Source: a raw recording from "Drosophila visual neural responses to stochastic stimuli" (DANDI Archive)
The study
The authors altered ion channel expression in single neuron types of the fly's motion-detection circuit and imaged neurons in the optic lobe of living flies viewing visual stimuli, to ask how the timing of excitatory and inhibitory inputs bears on the speed tuning of motion detection.

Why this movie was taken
It is one of many recordings collected to compare Tm3 neurons, excitatory medulla inputs to the direction-selective T4 cells, between manipulated and control flies; it was not chosen for what it shows. This female Drosophila carries RNAi against the potassium channel slowpoke in Tm3; the label also says "Axons". One panel shows two-photon GCaMP6f fluorescence (grey, brighter when calcium rises). The clip covers 0 to 59.69 s, an excerpt (raw frames 2173-2952 of 11577) with 4 raw frames averaged per movie frame, about 0.31 s apart, taking 13 Hz as the true rate (the series header says 3 Hz). Averaging hides faster changes. What was shown on the screen during the clip is not stored. Frames appear already motion-corrected, so black margins and jumps can be artefacts; 53 strongly shifted raw frames were moved back. Horizontal stripes or uniform flicker are probably stray stimulus light. Contrast is fixed within the clip; scale is unknown and orientation may be rotated or mirrored.

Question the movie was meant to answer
How does calcium in Tm3 neurons vary over time, and where, during a visual stimulus session when slowpoke is targeted by RNAi?

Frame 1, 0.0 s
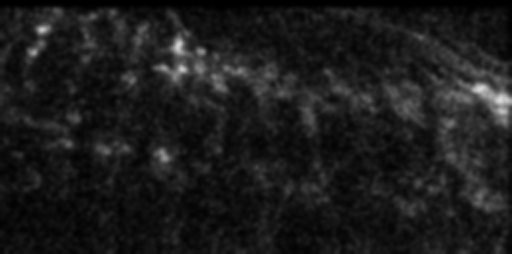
Tm3 neurons carry brightness-increment signals through the medulla, one of the optic lobe's stacked, columnar neuropils. Known anatomy gives each cell a cell body in the outer cortex, a neurite crossing the medulla with arbors in outer and inner layers (M1, M5 and M9/10 are the layers usually imaged), and an axon ending in the lobula. Light-ON signals reach Tm3 largely through L1, whose glutamate signal is inverted by glutamate-gated chloride channels together with GABAergic inhibition in the wider circuit (PMC6845231). Tm3 then excites T4 dendrites in layer M10, probably with acetylcholine (PMC5435463). T4 compares this input with differently timed excitation and inhibition to extract direction. Slowpoke is a BK-type potassium channel opened by depolarization and calcium; reducing it could slow repolarization and prolong calcium entry, though the RNAi's effectiveness cannot be judged here.

At this moment GCaMP6f fluorescence is uneven: small varicosity-like patches line one continuous band, a sparser row lies deeper, and faint processes run between them. These are probably two arbor strata joined by columnar neurites, consistent with the "Axons" label, but the exact layers are uncertain. The brightest clusters may be more active terminals, or simply contain more indicator or membrane. A single frame cannot separate these, nor show whether calcium is high or low, or whether the screen is driving the cells.

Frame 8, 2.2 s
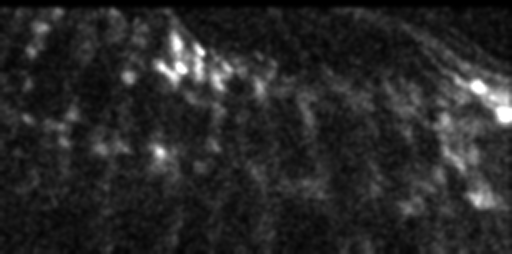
Calcium rises in Tm3 arbors of both strata together and then stays high for about two seconds. Between 0.0 and 0.3 s the brightest outer varicosities and the deep terminals beneath them both gain about half of their starting signal, and neighbours along the outer band and the swellings on the edge fibres gain less. The outer cluster and the edge swellings are strongest by 2.2 s, as is the deep terminal near the edge, which has roughly doubled. A rise shared by both arbor layers and by widely separated columns fits depolarization carried through whole cells across much of the imaged field, better than input to a few neighbouring columns. A brightness increment on the screen, relayed through L1, is a likely driver, but spontaneous activity is possible.

GCaMP6f usually decays within hundreds of milliseconds, so the plateau suggests continuing or repeated calcium entry. Ongoing visual drive would be enough to sustain it. Weaker slowpoke repolarization could contribute, but this fly alone cannot show that.

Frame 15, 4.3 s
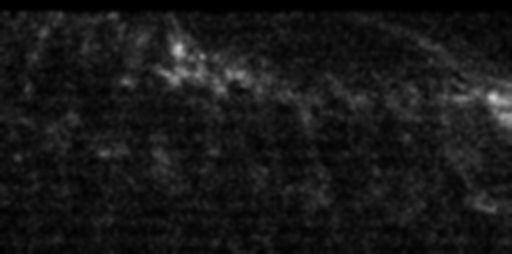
Calcium falls across the Tm3 arbors at the end of this interval, in both strata and over the whole field. The plateau holds until about 3.4–3.7 s apart from one brief dip at 2.8 s, which recovers within about a second and may be a short movement. Then the edge fibres drop first, by 4.0 s, and by 4.3 s the outer cluster and the deep terminals have both lost nearly half of their signal. The arbors keep their arrangement as they dim, and the background between them changes far less than they do, so a common end to depolarization explains the fall better than loss of focus. A drop of this size within a few tenths of a second suits GCaMP6f once calcium channels close and pumps and exchangers take over.

Faint, regular stripes of stray screen light strengthen at the same time. They suggest that the display changed as calcium fell, so withdrawal of visual drive is a likely cause. Decay this quick gives no sign of unusually slow calcium clearance, though without a matched control it cannot measure the effect of slowpoke RNAi.

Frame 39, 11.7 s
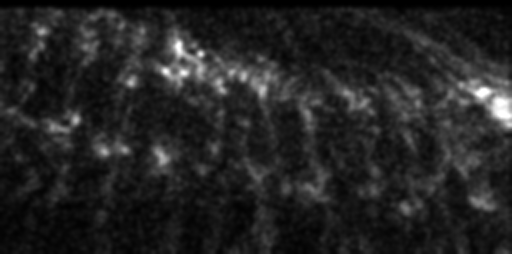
Calcium in the Tm3 arbors stays low for about four seconds and then rises again across the field. From 4.6 to 8.3 s both strata and the edge fibres sit at roughly half of their earlier level or less. The same beads, columnar neurites and deep terminals remain in the same arrangement when these frames are combined, so the cells are quiet and still in view rather than lost from the plane. Smearing in single frames, and the jump near 6.8 s that carries a blank margin with it, come largely from image alignment of a weak signal.

The stray-light stripes weaken at about 8.0 s. The edge swellings, the deep terminal near them and the nearby outer arbors jump by 8.6–8.9 s, the other deep terminals step up by 9.8 s, and the main outer cluster climbs mostly after 10.8 s. A change on the screen probably depolarizes the cells again. The two-second spread could mean that columns looking at different parts of the display are driven in turn, or that some build up more slowly. The deep terminal near the edge declines again after 10.5 s while the outer cluster is still rising, so the columns do not all follow one time course.

Regularly spaced neurites now join the strata, supporting columnar Tm3 anatomy, and faint processes continue deeper, probably axons heading for the lobula.

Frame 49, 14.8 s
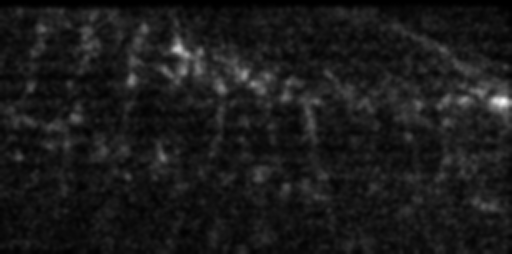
Calcium peaks in both Tm3 strata near 12.9 s and then falls together across the field. At 12.3 s the outer varicosities resolve into separate bright beads, with deeper terminals and the fine processes below them also clear. Outer and deep arbors are strongest at 12.9 s, partly helped by a brief increase in background light. By 14.2 s the outer cluster has dropped by about 40 percent and the deep terminals by about 60 percent, and the edge swellings have fallen similarly. The columnar neurites and outer beads are still distinct at 14.8 s while much dimmer than before, so the tissue is in view and the loss is mainly a fall in calcium, with pumps clearing it faster than channels admit it.

This is the second field-wide fall, just under ten seconds after the one near 4 s, and the stray-light stripes return with it as they did then. Such regularity points to a repeating visual stimulus that alternately drives and releases Tm3. The outer cluster stays brighter than its neighbours even when calcium is low, so part of its brightness is probably more indicator or membrane. The effect of slowpoke RNAi cannot be separated here.

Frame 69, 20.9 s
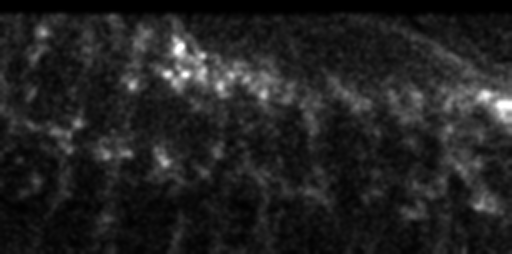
Calcium stays low in the Tm3 arbors until about 18 s and then rises for the second time in this recording's repeating sequence, again in both strata. From 15.1 to 17.8 s the signal is low everywhere; smearing makes single frames look emptier than they are, because the same beads and terminals persist when frames are combined. The stray-light stripes weaken by 18.5 s. The outer arbors nearest the edge and the edge swellings rise at 18.8–19.4 s, the deep terminals there follow closely, and the remaining deep terminals and the main outer cluster reach their bright level at 20.3–20.9 s.

Depolarization therefore appears to open voltage-gated calcium channels in outer and inner arbors of many columns, probably under renewed visual drive. The edge side leads the main outer cluster by about one and a half seconds, as it did from 8.6 s onward. That repeated order makes a chance focus shift less likely, and fits columns that view different parts of the display or that build up at different rates. About ten seconds separate this onset from the previous one.

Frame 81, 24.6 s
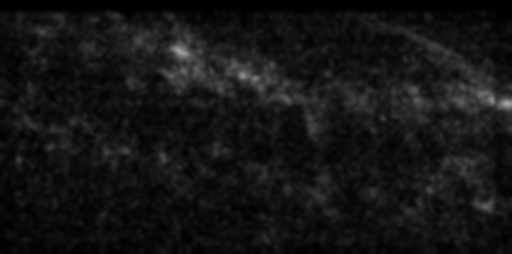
Calcium stays high in both Tm3 strata for about two and a half seconds and then falls across the field for the third time. At 22.2 s the outer varicosities separate into beads and columnar neurites run clearly from the outer stratum toward and past the deeper terminals, giving a good view of single Tm3 processes linking the layers. From about 23.1 s the outer arbors nearer the edge start to dim, while the main outer cluster still has a bright moment at 23.7 s. By 24.3 s the outer cluster and the deep terminals have lost around half of that signal, and the edge swellings about a third.

The three falls come about ten seconds apart, and the stray-light stripes return with this one too. A calcium drop that recurs on that schedule in both arbor layers is best explained by repeated removal of visual drive, with clearance overtaking entry. Some haze at 24.6 s and just after comes from imperfect alignment as the signal weakens, not from loss of the arbors. The high phase lasted about as long as the previous one, so its length probably follows the stimulus and says little about slowpoke.

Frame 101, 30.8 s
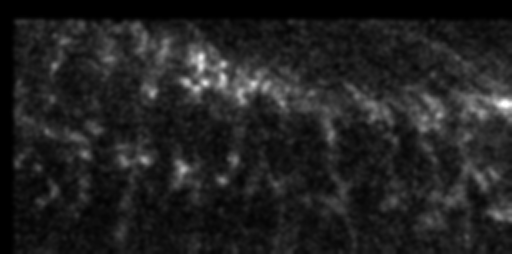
The Tm3 arbors pass through another low-calcium phase and then rise together, ending with both strata bright. From 24.9 to about 28 s the signal is low and nearly flat. The beads seem to return at 26.8 s and vanish at 27.7 s, but their summed signal hardly changes; the blank margins and smearing show that image alignment jumped along the stratum while the signal was weak. A swing of the brain is not needed to explain this.

The stray-light stripes fade near 28.6 s. The outer arbors nearest the edge brighten first and unevenly from then on, the edge swellings climb by 29.8 s, and the deep terminals and the main outer cluster step up at 30.5–30.8 s, nearly doubling from their low level. Calcium entering both arbor layers across several columns, probably as the screen drives Tm3 again, explains this sequence. The deep terminals are probably the M9/M10 arbors that contact T4 dendrites, so T4 would receive this rise too. Onset is slower and more ragged than the previous two, perhaps because the cells respond more gradually, or because alignment disturbs these frames. No slowpoke effect can be isolated.

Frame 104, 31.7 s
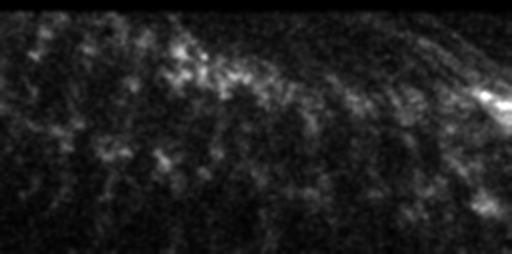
Tm3 calcium stays in its high phase here, interrupted by one brief dip shared by the whole field. At 31.1 s the columnar neurites narrow into distinct lines, several reaching deeper terminals, while the outer cluster is already weaker. By 31.4 s the outer cluster has fallen by about half, the deep terminals by nearly a third and the edge swellings by about a fifth, and all partly or fully recover by 31.7 s.

A dip and recovery within about 0.9 s is possible for GCaMP6f, so a momentary pause in calcium entry cannot be ruled out. A short movement that takes the arbors partly out of the plane would do the same and would explain why thin neurites give way to soft terminals. Because the dip is much shorter than the low phases and is followed by recovery, it does not end the response. The edge fibres resolve into parallel strands as more of the bundle comes into view, but their swellings dip and return with the other arbors. A slowpoke effect on calcium decay cannot be read here.

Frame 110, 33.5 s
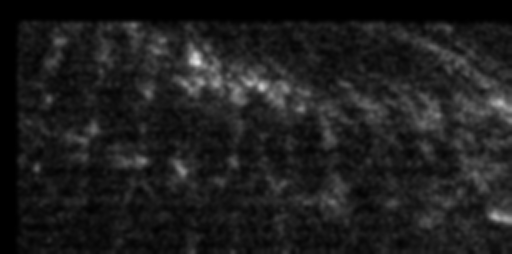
Calcium stays high in the Tm3 arbors until about 33.2 s and then starts its fourth field-wide fall. The smearing of the outer varicosities along their stratum at 32.3 and 32.9 s fits overlapping copies of the same arbors, so alignment jumps, rather than rapid movements of the brain, explain most of the apparent to-and-fro.

At 33.2 s the outer cluster, the deep terminals and the deep terminal near the edge brighten together, by about a quarter to a half. Shared depolarization of both arbor layers could do this, although background light also rises in that frame and accounts for some of the haze. By 33.5 s the outer cluster, the deep terminals and the edge swellings have all dropped, and the stray-light stripes are back. This fall comes about ten seconds after the previous one, as expected if a repeating stimulus has again released the cells. The deep terminal near the edge holds its signal a little longer, so the columns do not switch off at exactly the same moment. The timing seems set mostly by the stimulus and reveals nothing reliable about slowpoke.

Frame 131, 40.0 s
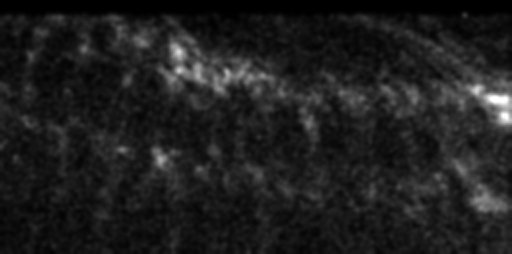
The Tm3 arbors go through a low-calcium phase and begin to rise again by the end of this interval. From about 34 to 38 s both strata are weak, and the deep terminals nearest the edge fade to about a third of their bright level. The outer varicosities stay beaded, and a single columnar neurite can still be followed from the outer stratum to the deeper one, so the plane is held and the loss is mainly calcium. The sideways offset in these frames travels with the blank margin and so comes largely from image alignment.

The stray-light stripes fade near 38.8 s. Recovery starts on the edge side: a thin neurite and the terminal it points to return by 38.8–39.4 s, and the edge swellings climb through 40.0 s. The other deep terminals have a first rise near 39.1 s, and the main outer cluster begins to climb only at 40.0 s, about 40 percent above its low level. This edge-first order matches the earlier onsets. Renewed visual drive reaching columns in turn, or building up faster in some arbors than others, would explain it.

The terminal near the edge is a broad cluster again, supporting the idea that its earlier narrow bar was another view of the same arbor.

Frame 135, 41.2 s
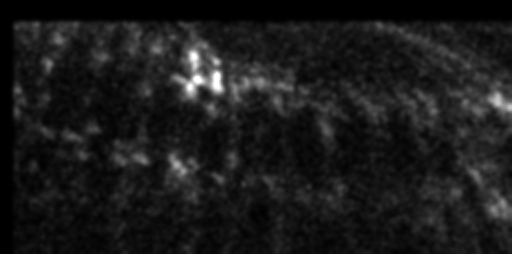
The Tm3 rise continues and spreads to the main outer cluster, with the deep terminals below rising alongside it. Between 40.3 and 40.6 s the outer varicosities gain about a third and then hold near that level to 41.2 s. The deep terminals gain a similar share by 40.9 s, while neighbours further along the outer stratum change little. Calcium therefore seems to enter both arbor layers of a few columns, probably because depolarization is carried between them, although outer and deep arbors here need not belong to the same cells.

This cluster joins a response that had already begun on the edge side, so its later rise looks like part of a field-wide high phase rather than a separate local event. An ON signal, probably through L1, is a likely driver. The haze over the surrounding tissue at 40.6 and 40.9 s is extra background light that disappears by 41.2 s, which makes the beads look sharper there without a further rise. Weaker slowpoke could enlarge such a response, but that cannot be tested here.

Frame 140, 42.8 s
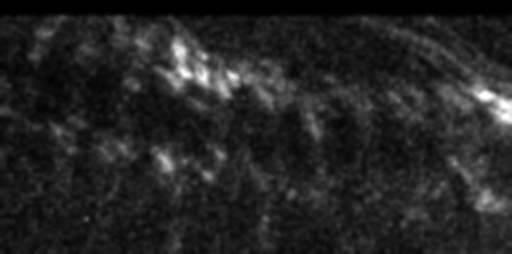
Calcium stays high in both Tm3 strata, apart from one brief dip. The main outer cluster weakens slightly at 41.5 s and is back to its plateau by 41.8 s, so the response has not decayed. Neighbouring varicosities that stand out at 42.2 and 42.8 s are real arbors, but their signal merely fluctuates, which gives no clear sign of activity spreading to new columns.

At 42.5 s nearly everything turns hazy, and the outer and deep arbors lose between a third and a half of their signal for one frame before returning fully at 42.8 s. Part of this is overlap of differently aligned images of the same arbors; the remaining loss could be a short movement or a momentary dip in calcium. The edge swellings do not lose signal and stay bright, which argues against a field-wide pause in Tm3 drive. A plateau that resumes at the same level suggests that calcium entry continues throughout, as expected while visual drive persists. No slowpoke effect can be read.

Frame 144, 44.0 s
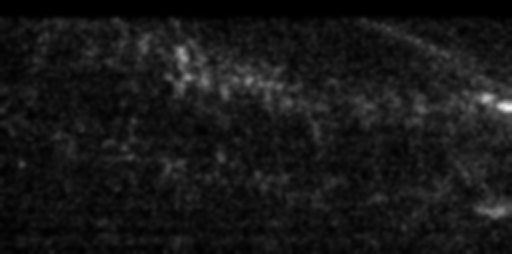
Calcium peaks in the Tm3 outer varicosities at 43.1–43.4 s and then falls across both strata, the fifth field-wide fall. The outer cluster is as bright at 43.1 and 43.4 s as at any time so far, then loses more than half of its signal by 44.0 s. The deep terminals begin to decline slightly earlier and fall further, and the edge swellings drop at 43.7 s. Beads at 43.7 s recall their 42.8 s arrangement but are dimmer, so the same arbors are in view and the loss is mainly calcium. That pace suits GCaMP6f as calcium is cleared after channels close.

The fall comes about ten seconds after the one near 33.5 s, and stray-light stripes strengthen again as it begins. Withdrawal of visual drive is therefore the most likely cause. The deep terminal near the edge holds up a little longer than the others and narrows to a bar, perhaps another view of the same arbor. The decline is prompt in both layers, but without a matched control it cannot reveal slowpoke's effect.

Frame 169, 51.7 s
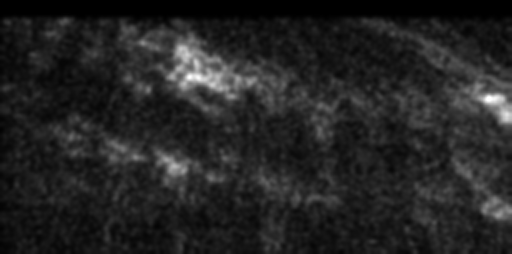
The Tm3 arbors remain in a low-calcium phase for about four seconds and then rise again in both strata. From 44.3 to 48.3 s the deep terminals, outer cluster and edge swellings all sit at roughly half of their bright level or less. The same beads, neurites and deep terminals stay in view when these frames are combined, so reduced input explains the dimming better than displacement. The sideways offset accompanies the blank margin and is largely image alignment.

The stray-light stripes weaken at 48.6 s. The edge swellings, the deep terminals and the outer arbors nearer the edge brighten by 48.6–49.2 s, and the columnar neurites reappear with them. The main outer cluster gains more slowly and reaches its plateau only at 50.8–51.1 s. By 51.7 s it forms a broad bright patch, with the deep terminals below at their strongest so far. Visual drive that depolarizes both arbor layers would fit, reaching the edge-side columns about two seconds before the outer cluster or building up more slowly there. The merging of the beads at 51.7 s partly reflects smearing along the stratum, so the patch's shape should not be over-read. The effect of slowpoke RNAi remains open.

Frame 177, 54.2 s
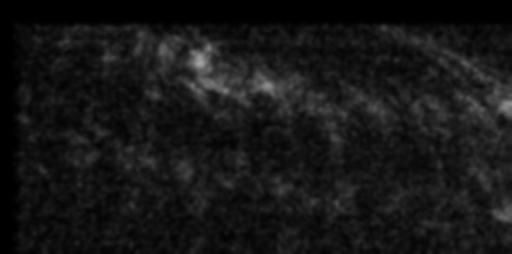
Calcium declines in two steps: first partly in the central Tm3 columns, then across the whole field. The broad patch at 51.7 s resolves by 52.0 s into separate bright varicosities, several drawn out along the columnar axis, with a bright deep terminal below. Alignment smear blurs them at 52.6 s, but nearly the same beads return at 52.9 and 53.2 s. They are about a quarter dimmer than at 52.0 s, and the deep terminals have lost about 40 percent, while the edge swellings and the deep terminal beside them stay bright. Because neighbouring arbors hold steady, this looks like calcium clearance in particular columns, perhaps adaptation or a stimulus that has moved on, though a small tilt could contribute.

From 53.5 to 54.2 s all regions fall together, with the edge swellings losing about half of their signal. The stray-light stripes return at about the same time, roughly ten seconds after they last did, so visual drive has probably ended again. The sideways step at 54.2 s comes with a blank margin and reflects image alignment; the arbors themselves are dimmer but still present. Without a matched control, slowpoke's effect stays unresolved.

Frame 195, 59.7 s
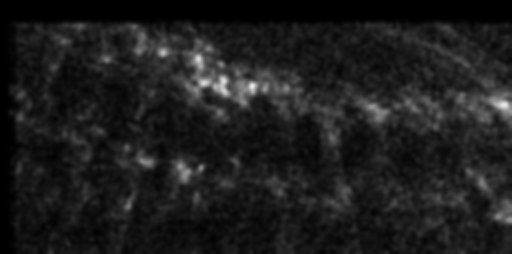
The Tm3 arbors stay in a low-calcium phase for about four seconds and then start another rise, the sixth in this recording to follow a low phase. From 55 to 58 s the deep terminals are faint and the outer varicosities persist as soft clumps, with a short columnar neurite still visible below the outer stratum. The same beads and terminals are present when these frames are combined, so the cells are quiet rather than out of view.

The stray-light stripes weaken at 58.2 s. The deep terminal near the edge strengthens at 58.5 s, the outer arbors nearer the edge and the edge swellings follow at 58.8 s, and the main outer cluster jumps only at 59.7 s, by more than four fifths, as the other deep terminals also gain. Edge side first, main outer cluster last is the order of earlier onsets, which supports a reproducible calcium response over a chance change of focus. Renewed visual drive depolarizing both arbor layers is the likely cause.

The outer cluster has been brightest in high and low phases alike, suggesting more indicator, membrane or resting calcium there as well as a response. Without a control, slowpoke's effect remains unresolved.

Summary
Tm3 cells receive light-ON signals in medulla columns, largely through L1, and excite T4 dendrites for motion detection. Depolarization admits calcium into their arbors, which GCaMP6f reports; slowpoke channels would normally help repolarize them. Here two probable arbor strata, joined by columnar neurites (clearest near 12.3, 22.2 and 31.1 s), kept their arrangement for a minute.

The main event is a field-wide calcium rhythm of about ten seconds, roughly five high and five low. Calcium is high until about 4 s and again at about 9–13.5, 19–24, 29–33.5, 39–43.5 and 49–53.5 s, and is rising once more at 59.7 s. Both strata and the edge fibres take part. Combined low-phase frames still show the same beads, neurites and deep terminals, so these cells were quieter, not lost from the plane. Sideways jumps mostly follow the blank margins left by image alignment, and many hazy frames fit overlapping copies of the same arbors. Brief dips, as at 2.8 and 31.4 s, may be real movements.

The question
When: calcium rises and falls on a cycle of about ten seconds, most likely locked to the stimulus session. Regular stripes of stray screen light strengthen in the low phases and fade in the high ones, and a control fly and another slowpoke-RNAi fly from the dataset show the same period with stable tissue. What the screen showed in each phase is not known. In other flies Tm3 calcium rises to light ON (PMC6845231), so ON drive in the high phase is plausible.

Where: above local background, high-phase signal is about 1.7 times the low-phase level in the main outer cluster, about 2 times in the main deep terminals and edge swellings, about 2.7 times in the deep terminal near the edge, and only about 1.25 times along the middle of the outer stratum. Because the control fly has the same cycle, the rhythm itself is not an effect of slowpoke RNAi; any effect on amplitude or decay needs matched stimuli and more flies.

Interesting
First, calcium stayed high for about five seconds at a time. GCaMP6f decays much faster, so calcium entry must have continued or repeated. I am fairly confident of the rhythm and less so of its driver. Aligning the recording to the stimulus log would settle it.

Second, onsets were staggered: arbors near the edge fibres rose first, and the main outer cluster followed about one to two seconds later, while the falls were nearly simultaneous. In the control fly most of the field rose almost together. Columns here may have viewed different parts of the screen, or some may have built up calcium more slowly. Confidence in the order is moderate, and in any cause low. Receptive-field mapping in RNAi and control flies would test it.

Third, the deep terminals were modulated more strongly than much of the outer stratum, and at 52–53 s the central columns declined while the edge side stayed bright. Arbors may differ in calcium handling, input or indicator content, which would matter for output to T4. Sparse labelling with a calcium-independent marker, imaging both layers of one cell during timed flashes, would separate these.

